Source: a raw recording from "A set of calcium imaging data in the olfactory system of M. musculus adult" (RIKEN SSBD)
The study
In vivo two-photon GCaMP imaging (variant not recorded) of the adult mouse olfactory system, from sensory neurons in the nose to mitral/tufted cells in the bulb, comparing activity during nasal airflow and during odours.

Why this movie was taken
It is one of several repeat trials on the same bulb field (posterior1) at different airflow rates; this is rate 50 (probably mL/min), trial 2. GCaMP is imaged in olfactory sensory neuron axon terminals in glomeruli. Both panels show the same 509 x 509 µm field, 1.99 µm per pixel. Left: fluorescence in gray, fixed contrast, lightly smoothed. Right: dF/F against the mean of 0-9 s, blurred by 4 µm (black no change, red +12%, yellow +32%, white +60% or more, blue -10%, cyan -20%). 104 frames, 0.429 s apart, 3-frame running mean, 0.0 to 44.2 s. Stimulus times are not recorded; an onset near 13 s is only inferred from other trials of the series. No motion or bleaching correction; single sniffs cannot be resolved, and fast flicker or banding may be aliasing. The trial was not chosen for its content and may be uneventful.

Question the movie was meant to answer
Does calcium in the axon terminals change during nasal airflow at this rate, and if so when and in which glomeruli?

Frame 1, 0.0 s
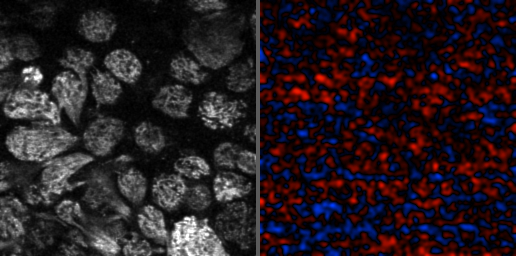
The axon terminals of olfactory sensory neurons are being filmed where they enter the mouse olfactory bulb. In mice, each neuron generally expresses one odorant receptor, and axons sharing that receptor converge on the same few glomeruli, where they release glutamate onto mitral, tufted and periglomerular cells. GCaMP here reports presynaptic calcium, which rises when spikes open voltage-gated channels and which drives release. Dozens of glomeruli, mostly 60-100 µm across, are packed with labelled terminals. Their mottled interiors probably reflect axon-rich zones interleaved with unlabelled dendrites, and the dark gaps are probably juxtaglomerular cell bodies and neuropil. Some glomeruli taper into streaked bundles, where axons from the nerve layer gather and enter.

The experiment asks whether airflow alone excites these axons. Other work shows that many sensory neurons respond to mechanical pressure as well as to odorants, so flow could recruit a subset of glomeruli.

For now the terminals appear to be at rest: the small rises and falls in dF/F cross glomeruli and gaps alike, and none fills a glomerular outline. Their faint row-wise banding could be tissue pulsation or aliased breathing. A few glomeruli are much brighter, but this may reflect more GCaMP or denser axons as readily as higher resting calcium.

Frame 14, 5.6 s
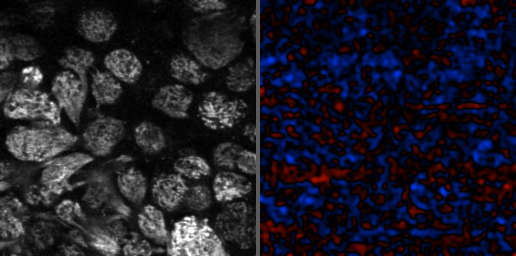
The sensory terminals stay at rest through these first 5.6 s: no glomerulus rises or falls as a unit, and the glomeruli keep the same brightness ranking. Axons sharing a receptor should load with calcium together, so a real input would tend to fill one glomerular outline and persist over several frames. The dF/F patches instead change place from frame to frame, and their bands run across glomeruli and gaps alike.

The one slower trend is a drift of a few percent, from slightly above the baseline mean in the first 3 s to slightly below it by 4.7-5.6 s. Because it spans most of the field, it is probably bleaching or a small shift in focus. A shared fall in resting calcium, for instance from weaker breathing-driven input, cannot be excluded, but it should be confined to the glomeruli. This quiet period gives the reference for airflow, and weak tonic firing could still be hidden in it.

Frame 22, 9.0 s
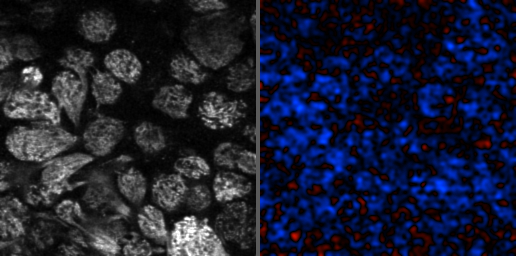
The sensory terminals still show no sign of an added input, since no glomerulus brightens as a unit and the small positive patches at 6.9-7.7 s cross borders and gaps. What changes is the shared level: it recovers to about baseline by 6.9-7.7 s, then falls a few percent below it across much of the field at 8.6-9.0 s. That recovery corrects my earlier note, because bleaching alone would not reverse; slow movement of the bulb through the focal plane is more likely.

The latest dip partly follows the outline of one rounded glomerulus right of centre, and is also clear over several on the opposite side. A brief lull in breathing-driven spiking could let presynaptic calcium fall there, but the dip also spreads into gaps, and the running mean makes 8.6 and 9.0 s overlapping samples. Focus remains the simpler explanation, and a flow response will have to exceed these swings.

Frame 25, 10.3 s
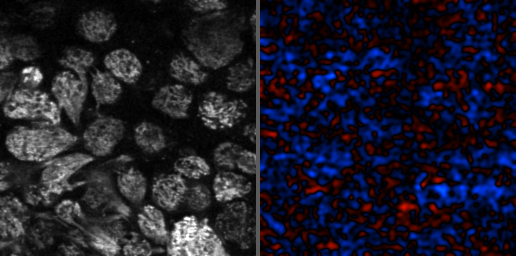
The terminals are drifting back toward their resting level, still without any sign of a flow-driven input. The shared dip of 8.6-9.0 s persists at 9.4 s, then breaks up, and by 10.3 s small rises and falls are again mixed across glomeruli and gaps. The rounded glomerulus right of centre loses its coherent dip over the same second, which weakens the idea of a lull in spiking specific to its receptor-matched axons.

The remaining loss lies mostly in row-aligned bands. One, from 9.4 s onward, crosses several neighbouring glomeruli in the lower right together with the tissue between them. Axons of different receptor identity are unlikely to lose calcium along a scan line, so slight pulsation of the bulb during scanning probably explains it. A few small rises at 10.3 s sit near glomerular borders, as a slight tissue shift could produce, and none fills a glomerulus.

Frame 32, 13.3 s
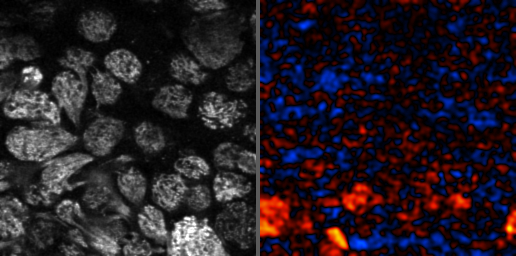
A subset of sensory axons has begun to fire, and calcium is rising in their terminals one whole glomerulus at a time. Nothing coherent appears through 12.9 s, but at 13.3 s a glomerulus at the lower left edge, a dim one nearer the centre and a small one among the axon bundles near the bottom rise by roughly 10-20% on average. One at the right edge rises by about 15%, and a dim one in the lower right by less than 10%. Filled outlines, with quiet tissue between them, distinguish this from the earlier swings and fit shared input to receptor-matched axons.

The timing matches the inferred airflow onset, and three other trials at this rate begin in the same glomeruli at the same time, so flow is the likely cause, through pressure or altered odorant delivery. The very bright glomerulus at the bottom does not join in, so strong resting signal does not predict response.

The running mean probably understates the rise. The upper glomeruli may be unresponsive, or scanned before the input arrived.

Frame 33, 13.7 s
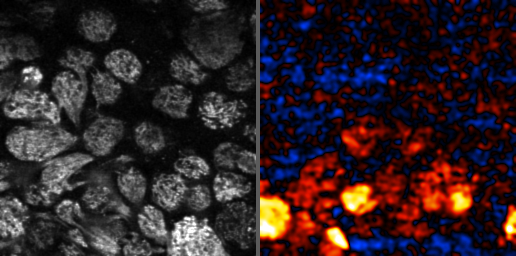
The sensory input is strengthening and reaching more glomeruli, each with its own response size. The three strongest near the bottom (left edge, dim central, small one among the axon bundles) average roughly 35-45% above rest, two to three times their level at 13.3 s. The dim lower-right glomerulus reaches nearly 30%, while the larger speckled one touching it rises only about 10%. This step between neighbours suggests that receptor identity, or where the parent neurons sit in the nose, sets the drive, rather than position in the bulb.

Weaker rises of about 5-10% now appear in the streaked glomerulus to the left, two mid-field glomeruli and one above the lower-right pair. They may be less sensitive to the input or slightly later. Much of the growth in the strong glomeruli is probably the running mean smearing an abrupt onset, since a step in firing would climb this way over three samples.

The very bright bottom glomerulus still does not respond, although its smaller left-hand neighbour begins to rise. Most upper glomeruli stay near rest.

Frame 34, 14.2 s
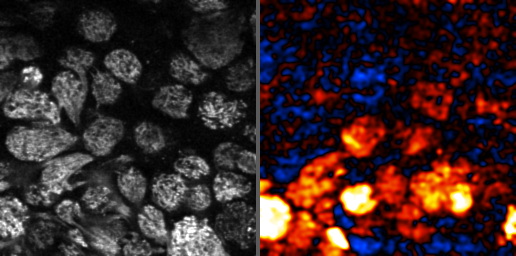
The responding axons are still loading calcium, and weaker glomeruli follow the strong ones with a short lag. The left-edge, dim central and small bundle glomeruli reach about 60% or more across much of their area, where the display saturates, so their further growth cannot be read there. The streaked glomerulus climbs from about 5% to over 10%, and the speckled one in the lower-right pair from about 10% to over 20%. The speckled one remains about half as strong as its dim partner, and the absolute gap between them widens. Their step is therefore mainly a difference in drive, with slightly later recruitment added, although the running mean also stretches the rise.

The glomerulus between the dim central one and the lower-right pair now fills its outline, the smaller neighbour of the very bright bottom glomerulus rises by nearly 10%, and one above mid-field begins to rise weakly. This spread probably reflects less sensitive neurons, or neurons reached later by the flow.

In the rounded mid-field glomerulus, the strongest rise stays along one edge, perhaps because axons are denser there. The very bright bottom glomerulus and most upper ones remain unresponsive, so the input is still selective.

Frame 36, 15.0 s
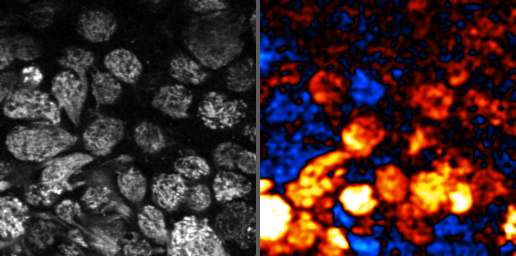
The axon terminals are now diverging: some glomeruli are still loading while the earliest responders level off, and a few fall below rest. The streaked glomerulus climbs to roughly 20%, with brighter patches, and the one between the dim central glomerulus and the lower-right pair fills in more strongly. The teardrop-shaped glomerulus in the upper left joins late at about 10%, so calling most upper glomeruli unresponsive was partly premature. Meanwhile the small bundle glomerulus dims from its peak, and the dim lower-right one weakens slightly, perhaps because their axons adapt or their drive is ending.

The teardrop's immediate neighbour loses about 10% across its whole outline, deepening over three samples. Such opposite changes in adjacent glomeruli argue against bleaching or a uniform focus shift. Tonic firing may have dropped. Interneurons can also suppress presynaptic calcium through GABA-B receptors, but other work finds this feedback largely within the excited glomerulus [PMC7335155], whereas this one was never visibly excited. The broader loss over the large left-hand glomeruli spreads into gaps, so movement could still contribute there.

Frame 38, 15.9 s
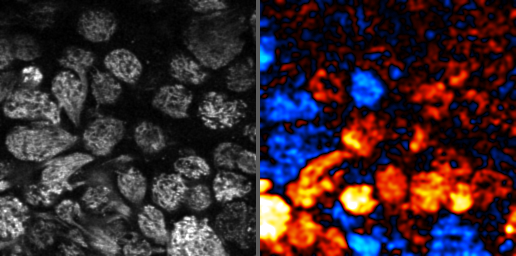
The strongest sensory inputs are now past their peak, and presynaptic calcium is falling while the suppressed glomeruli sink further. The small bundle glomerulus falls fastest, from about 50% to 20%, while the dim central, left-edge and lower-right glomeruli begin to leave display saturation. The streaked glomerulus and the teardrop also weaken, but the one beside the dim central glomerulus barely changes. Such unequal decay suggests receptor-specific adaptation or falling spike rates. The stimulus log is missing, but at flow rates of 200 and 300 the same axons stay loaded for about 10 s after onset, so air is probably still moving here; a weak flow may sustain firing only briefly.

The teardrop's suppressed neighbour now falls past 10%. The very bright bottom glomerulus is also clearly below rest by about 10%, so it no longer counts as simply unresponsive. The loss on the left now follows the outlines of the large glomeruli more closely, weakening the movement explanation I left open. Reduced tonic firing or presynaptic inhibition could explain these deepening dips; a small shared downward drift may add to them, but cannot explain the unequal declines.

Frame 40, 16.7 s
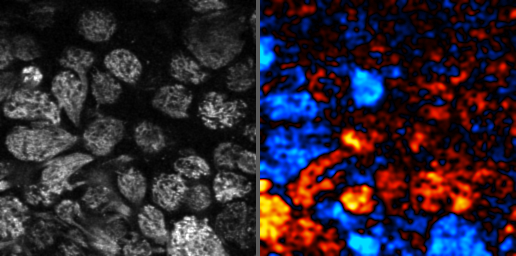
The driven axons keep unloading calcium, while the suppressed glomeruli stay low or sink further. The left-edge and dim central glomeruli fall from saturation to roughly 30-40%, and the dim lower-right one to about 20-25%. The glomerulus beside the dim central one, which had barely changed, now decays too, so it lagged rather than held its response. Such broad decline suggests that drive has fallen across responding receptor types, through adaptation or weaker input; GCaMP's own slow decay hides how abruptly firing dropped.

In the rounded mid-field glomerulus, most of the interior returns toward rest, but the patch along one edge stays near 30%. Denser axons alone should not prolong a response, so that patch may belong to a separate axon group or a neighbouring glomerulus.

The teardrop's suppressed neighbour reaches about -15%. Losses also spread along the axon bundles below the dim central glomerulus and into some gaps, so movement or a shared drift probably contributes there.

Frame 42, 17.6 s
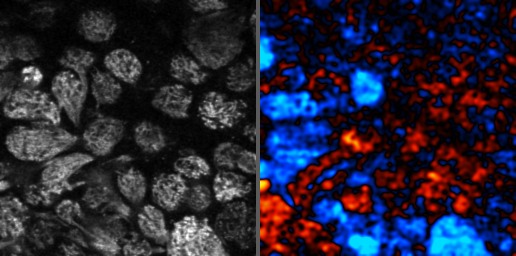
The driven axons keep unloading calcium quickly, while suppression outlasts excitation. The left-edge and dim central glomeruli fall by more than half again, from about 30-40% to 10-15% in 0.9 s, and the streaked glomerulus and the one beside the dim central one sink below 10%. A time constant of about 1.1 s could be little more than calcium clearance and GCaMP unbinding, so firing has probably dropped sharply. The edge patch of the rounded mid-field glomerulus loses less and is now among the strongest signals, which supports a separate axon group with longer-lasting drive.

The very bright bottom glomerulus deepens across its outline to about -15 to -20%. Its smaller left-hand neighbour, which had briefly risen by about 10%, now falls below rest, so one receptor-matched group can be excited and then suppressed. The teardrop's neighbour has levelled off near -15%. This persistence could reflect slow presynaptic inhibition or reduced tonic firing, for instance if flow clears ambient odorants; the movie cannot separate them. In the large left-hand glomeruli, row-aligned banding suggests that movement adds to the loss.

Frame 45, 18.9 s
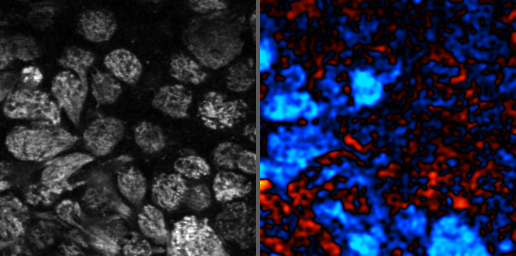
The driven axons have nearly finished unloading calcium, while suppression is now the larger part of the response. The left-edge and dim central glomeruli are back within a few percent of rest. The dim lower-right glomerulus keeps a small rise, and a fragment at the left edge, which peaked later than the others, stays at about 20-30%, so at least one receptor-matched group probably still has drive.

The teardrop's neighbour holds its loss at about 15-20%, and the upper large left-hand glomerulus stays near -15%. Their banding gives way to more even loss within their outlines, favouring a real calcium fall. The very bright bottom glomerulus has stopped deepening and eases slightly, so suppression follows different time courses, as receptor-specific loss of tonic input or local presynaptic inhibition could produce.

The edge patch of the rounded mid-field glomerulus shrinks to a thin rim near 15%. Slight tissue displacement may contribute to the rim, but the same patch outlasts its glomerulus in other trials, which keeps the separate-axon-group idea alive. The streaked glomerulus shows paired gain and loss along its length, as a small displacement would produce.

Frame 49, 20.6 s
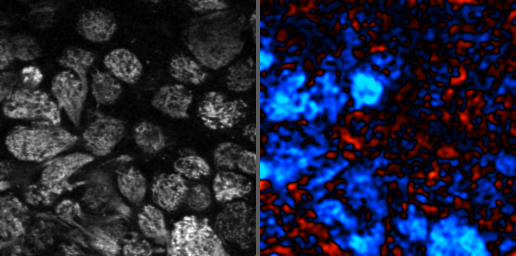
The driven axons have lost almost all their added calcium, and some now pass below rest rather than simply returning to it. The fragment at the left edge falls from 20-30% to about 10-15%, so the lasting drive I inferred there is ending, and the dim lower-right glomerulus is now near baseline. The dim central glomerulus turns mildly negative across most of its area by 20.6 s, and the teardrop, a late weak responder, also dips. Such undershoots could reflect reduced spontaneous firing after strong activity or lingering presynaptic inhibition; they recur in other trials of this field, although the shared drift could account for a few percent.

Suppression persists without deepening overall. The teardrop's neighbour holds near -20%, so its axons have reached a steady low state. The very bright bottom glomerulus and the upper large left-hand one also hold, near -15%, whereas the lower large one begins to recover. The thin positive rim on the rounded mid-field glomerulus barely changes; a small displacement or weak lasting drive could maintain it.

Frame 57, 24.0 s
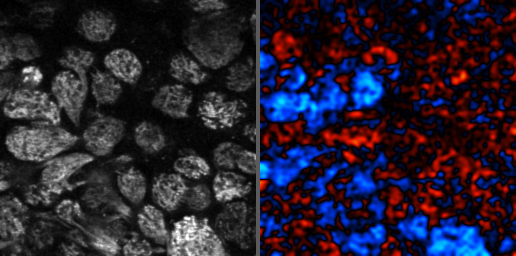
Suppression is now the main remaining response, and it has begun to lift slowly. The teardrop's neighbour eases from about -20% to about -15% but stays low across its outline, as do the very bright bottom glomerulus and the upper of the large left-hand ones. Such persistence about 10 s after onset, well beyond GCaMP's own decay, fits lasting loss of tonic input or slow presynaptic inhibition. The easing coincides with the time at which stronger flows stop driving this field in other trials, about 23.5 s, so release from airflow is a plausible trigger. Much of the field, gaps included, also shifts up by a few percent between 22.7 and 23.6 s, so movement probably adds to it.

A dim upper-left glomerulus above the small bright one, flat or slightly low until now, rises by about 5-10%. The same glomerulus rises late in other trials at this rate, so this is probably a delayed calcium response, perhaps a rebound when flow ends.

The row-aligned rise through the rounded mid-field glomerulus and its large left-hand neighbour crosses tissue of different receptor identity, so movement explains it better. The dim central glomerulus stays mildly negative, which favours a small true undershoot.

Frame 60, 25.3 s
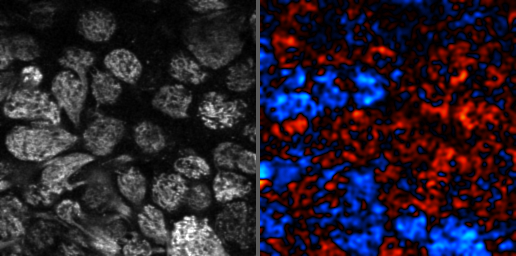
The suppressed axons are recovering, but slowly and unevenly, and none of the first responders is re-excited. The teardrop's neighbour eases again, from about -15% to nearer -10%, and is now patchy rather than evenly low; the very bright bottom glomerulus also eases slightly. The upper large left-hand glomerulus and the teardrop stay below rest. Presynaptic calcium is therefore probably rising as tonic firing resumes or inhibition fades, though a small shared upward shift may add to it. The dim upper-left glomerulus holds its small late rise, strongest along its upper margin, so its delayed response has outlasted a flicker.

The band through the rounded mid-field glomerulus breaks up within about a second, which supports tissue movement rather than renewed spiking. A similar weak rise now runs through the coarse-textured glomerulus near the right edge and the tissue beside it. Because it crosses gaps, movement is again the likelier cause, although a small calcium rise in that glomerulus cannot be excluded.

The dim central glomerulus remains mildly negative, so its undershoot has lasted about 5 s, longer than I would expect from brief flicker.

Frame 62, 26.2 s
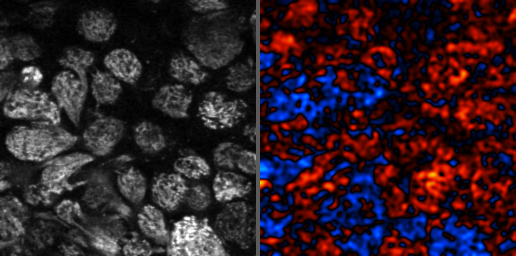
The suppressed axons keep recovering, and one earlier responder may be loading calcium again. The teardrop's neighbour now holds only broken patches of loss, mostly within 10% of rest, and the deepest losses in the very bright bottom glomerulus fade to about -10%. Tonic firing is probably returning, or presynaptic inhibition wearing off. The upper large left-hand glomerulus recovers less, so its axons stay low longer.

In the speckled member of the lower-right pair, a weak rise at 25.7 s strengthens to roughly 15-25% by 26.2 s, largely within its outline. Those axons responded to the first input, so renewed spiking is possible, but the overlapping samples and weaker rises in nearby gaps leave tissue movement open. The streaked glomerulus gains only along one side, and a rim brightens around the rounded glomerulus beside the teardrop's neighbour; both fit a slight displacement. The coarse-textured glomerulus near the right edge stays weakly raised without growing, so its cause remains unresolved.

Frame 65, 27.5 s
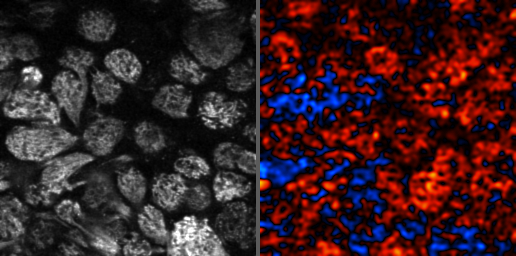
The suppressed axons keep recovering only partway, and the possible second loading of one earlier responder has stalled. In the speckled member of the lower-right pair, calcium signal peaks near 26.6 s at about 20-30% in its brightest patches, then holds or eases slightly. Its neighbours above and toward the right edge, with some gaps between them, now share a weaker rise, so a small shift in focus probably contributes and renewed spiking looks less likely than at 26.2 s.

The rim on the rounded glomerulus beside the teardrop's neighbour closes into a nearly complete ring. A sideways shift should pair gain with loss on opposite edges, so I now favour axial movement, which would bring a wider section of the glomerulus into focus.

The dim central glomerulus loses part of its undershoot, but the upper large left-hand glomerulus, the teardrop and the very bright bottom one stay patchily below rest. Against a generally rising field, this suggests that reduced firing or presynaptic inhibition there has not fully lifted.

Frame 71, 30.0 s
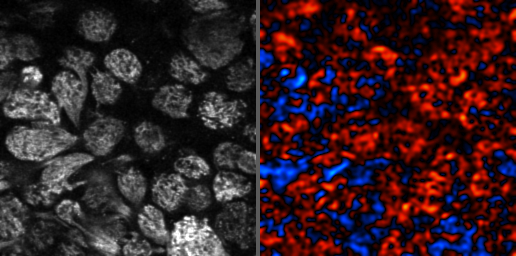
The possible second loading is fading, while the last suppressed axons remain only partly recovered. The speckled member of the lower-right pair holds its 20-30% patches until about 29.2 s, then breaks into weaker spots by 30.0 s. Its neighbours weaken over the same second, so this shared rise and fall fits slow bulb movement better than renewed spiking, though a weak input cannot be ruled out.

The coarse-textured glomerulus near the right edge now gains along its upper and left margins but loses in its interior, and the ring around the rounded glomerulus opens into an upper crescent. The field has moved sideways by only about 0.3 µm since the start and barely at all since 27.5 s. That small lasting shift suits the crescents, but slight axial movement is the better explanation for the changes of the last few seconds.

The teardrop's neighbour is now mixed around rest, whereas the very bright bottom glomerulus and the upper large left-hand one stay slightly and patchily low, probably through lingering inhibition or reduced tonic firing. The dim upper-left glomerulus stays raised. Part of a right-edge glomerulus falls gradually from 28.8 s; because its outline is not filled, movement remains likely.

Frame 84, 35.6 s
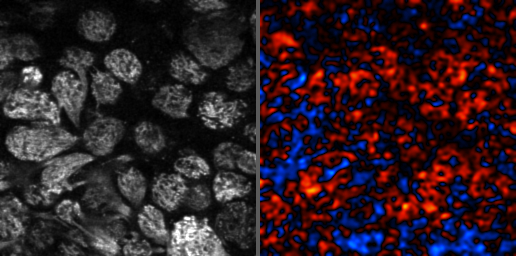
The sensory axons stay close to rest, apart from small lasting differences in two glomeruli. The very bright bottom glomerulus remains low, averaging only about 2-5% below rest with patches near -10%, more than 20 s after the response began. That is longer than calcium clearance should take, so slightly reduced tonic firing may persist, though bleaching or a changed focal plane could now contribute. The dim upper-left glomerulus keeps the opposite state, a rise of 5-10% across the interval, strongest along its upper margin; weak continued firing is possible, with displacement probably adding to the margin.

The teardrop's neighbour is mixed or slightly low until about 32 s, then slightly above rest by 35.6 s, so its suppression has essentially lifted.

The speckled lower-right glomerulus and the ring on the rounded upper one vary by only a few percent together with their surroundings, so shared bulb movement remains the likelier cause.

At 35.6 s one end of the streaked glomerulus gains about 25%, while its opposite margin keeps a fixed loss. This partial rise probably reflects displacement, not renewed spiking.

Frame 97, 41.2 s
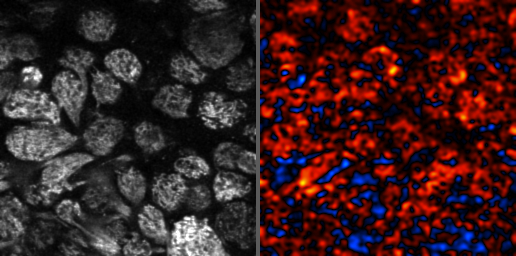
Most sensory axons remain near rest, and none of the first responders shows a new sustained input. The two large left-hand glomeruli, still patchily low at 35.6-36.5 s, turn mostly slightly positive by 40.3-41.2 s. Tissue between glomeruli and other upper glomeruli rises a few percent at the same time, so shared movement probably adds to any return of tonic firing. The dim upper-left glomerulus keeps its earlier 5-10% rise without growing.

The very bright bottom glomerulus averages about 3-6% low until 39.5 s, with patches near -10%, then its loss shrinks under this rising field. Nearby axon bundles have carried a similar loss. That weakens the case for inhibition confined to terminals: reduced firing along the axons, or a changed focal plane, would affect both.

The speckled lower-right glomerulus averages about 7% above rest around 37.3-39.5 s, with brighter patches. Weak spontaneous input is possible, but neighbours share the rise and it is missing from other trials. The streaked glomerulus keeps its paired gain and loss, and a small bright upper-left glomerulus holds a loss crescent along one edge, both supporting lasting displacement.

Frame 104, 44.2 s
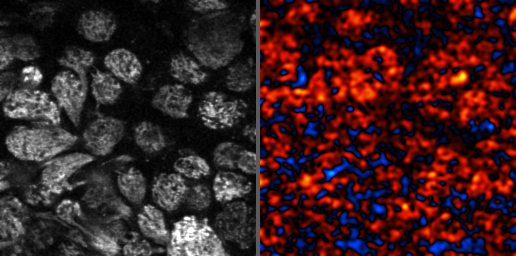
Most sensory axons end the recording near rest, with no new input confined to one glomerulus. The two large left-hand glomeruli part: the upper one stays about 5% above rest, while the lower one returns close to baseline by 43.3-44.2 s, as does its rounded mid-field neighbour. Shared movement probably explains most of these small changes.

The teardrop's neighbour, once the most clearly suppressed, climbs to about 10% above rest across most of its outline. Rebound firing is possible, but the teardrop and other tissue at the same level rise with it, and the neighbour ends below rest in other trials at this rate, so displacement is more likely. The very bright bottom glomerulus is back at rest on average, with a partial loss toward its lower part. The dim upper-left glomerulus still holds its late rise. The streaked glomerulus retains its paired gain and loss.

In this trial, then, selective excitation begins near 13.3 s and is largely over by 20 s, while suppression in other glomeruli lasts until about 23 s and then lifts over several seconds. Airflow is the likely cause, and repeat trials agree, but without stimulus times the movie cannot prove it.

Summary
Olfactory sensory neurons carry nasal input to the bulb. Axons sharing a receptor converge on common glomeruli, where spikes admit the presynaptic calcium reported by GCaMP and trigger glutamate release. From 0 to 12.9 s these terminals stayed near rest, with only shared or row-aligned swings of a few percent, probably movement. At 13.3 s several glomeruli in the lower half of the field began loading calcium abruptly; by 14.2 s the strongest reached about 60% or more, saturating the display. Weaker glomeruli followed within about a second. Most responses fell from 15-16 s with a time constant near 1.1 s and were largely gone by 20 s, so drive was brief. Meanwhile other glomeruli, including the teardrop's neighbour and the very bright bottom one, fell 10-20% below rest from about 15 s; one small neighbour was first excited, then suppressed. Reduced tonic firing or presynaptic inhibition could explain this. Suppression held until about 23 s and then lifted unevenly over several seconds. At that time one dim upper-left glomerulus showed a small, lasting rise of 5-10%. Other late rises were ambiguous, and slow bulb movement probably explains most of them.

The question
Largely answered for timing and place. Terminal calcium clearly changes: 13.3-14.2 s shows selective rises in the left-edge, dim central, small bundle, dim lower-right and right-edge glomeruli, with weaker rises in the streaked, speckled and mid-field ones. The frames at 15.0-20.6 s show decay of these rises alongside decreases in the teardrop's neighbour, the very bright bottom glomerulus and the large left-hand ones. Filled outlines beside quiet or oppositely changing neighbours, with a sideways drift of only about 0.3 µm, make movement an inadequate explanation. Three other trials at this rate repeat the rises, the decreases and the late upper-left rise. At flow rates of 200 and 300 the same excited glomeruli stay loaded until about 23.5 s, which suggests that flow lasts about 10 s and that excitation here ended while air was still moving. What remains unproven is the cause: no stimulus times are recorded, and pressure cannot be separated from odorants carried by the air. Most other small changes after about 24 s cannot be assigned confidently to calcium.

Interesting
1. Excitation fades by about 20 s, but suppression lasts to about 23 s and beyond, close to the inferred end of flow. This could mean separate mechanisms, such as adaptation or weak drive versus lost tonic input or GABA-B inhibition. GABA-B feedback is reported to act largely within the excited glomerulus [PMC7335155], and blocking a nostril lowers resting glomerular activity [PMC13116878], so lost tonic firing is my first guess for glomeruli that were never excited. I am fairly sure of the time difference, unsure of its cause. Test: block GABA-B receptors locally while logging flow and breathing.

2. Some strong responders are dim at rest, notably the dim central glomerulus, while several suppressed ones are bright. Bright glomeruli might have more tonic firing to lose. Confidence is low: GCaMP level and a small baseline also affect dF/F. Test: add a calcium-insensitive reference label, then silence nasal input and measure the remaining fluorescence.

3. Neighbouring glomeruli differ in sign, size and timing, as with the teardrop and its suppressed neighbour, and one responds only after about 23 s. Receptor identity or the parent neurons' location in the nose could set flow sensitivity. I am confident of the differences, which repeat across trials, not the cause. Test: repeat across filtered-air flow rates, map odour tuning, and use receptor-tagged lines to trace each glomerulus to the epithelium.

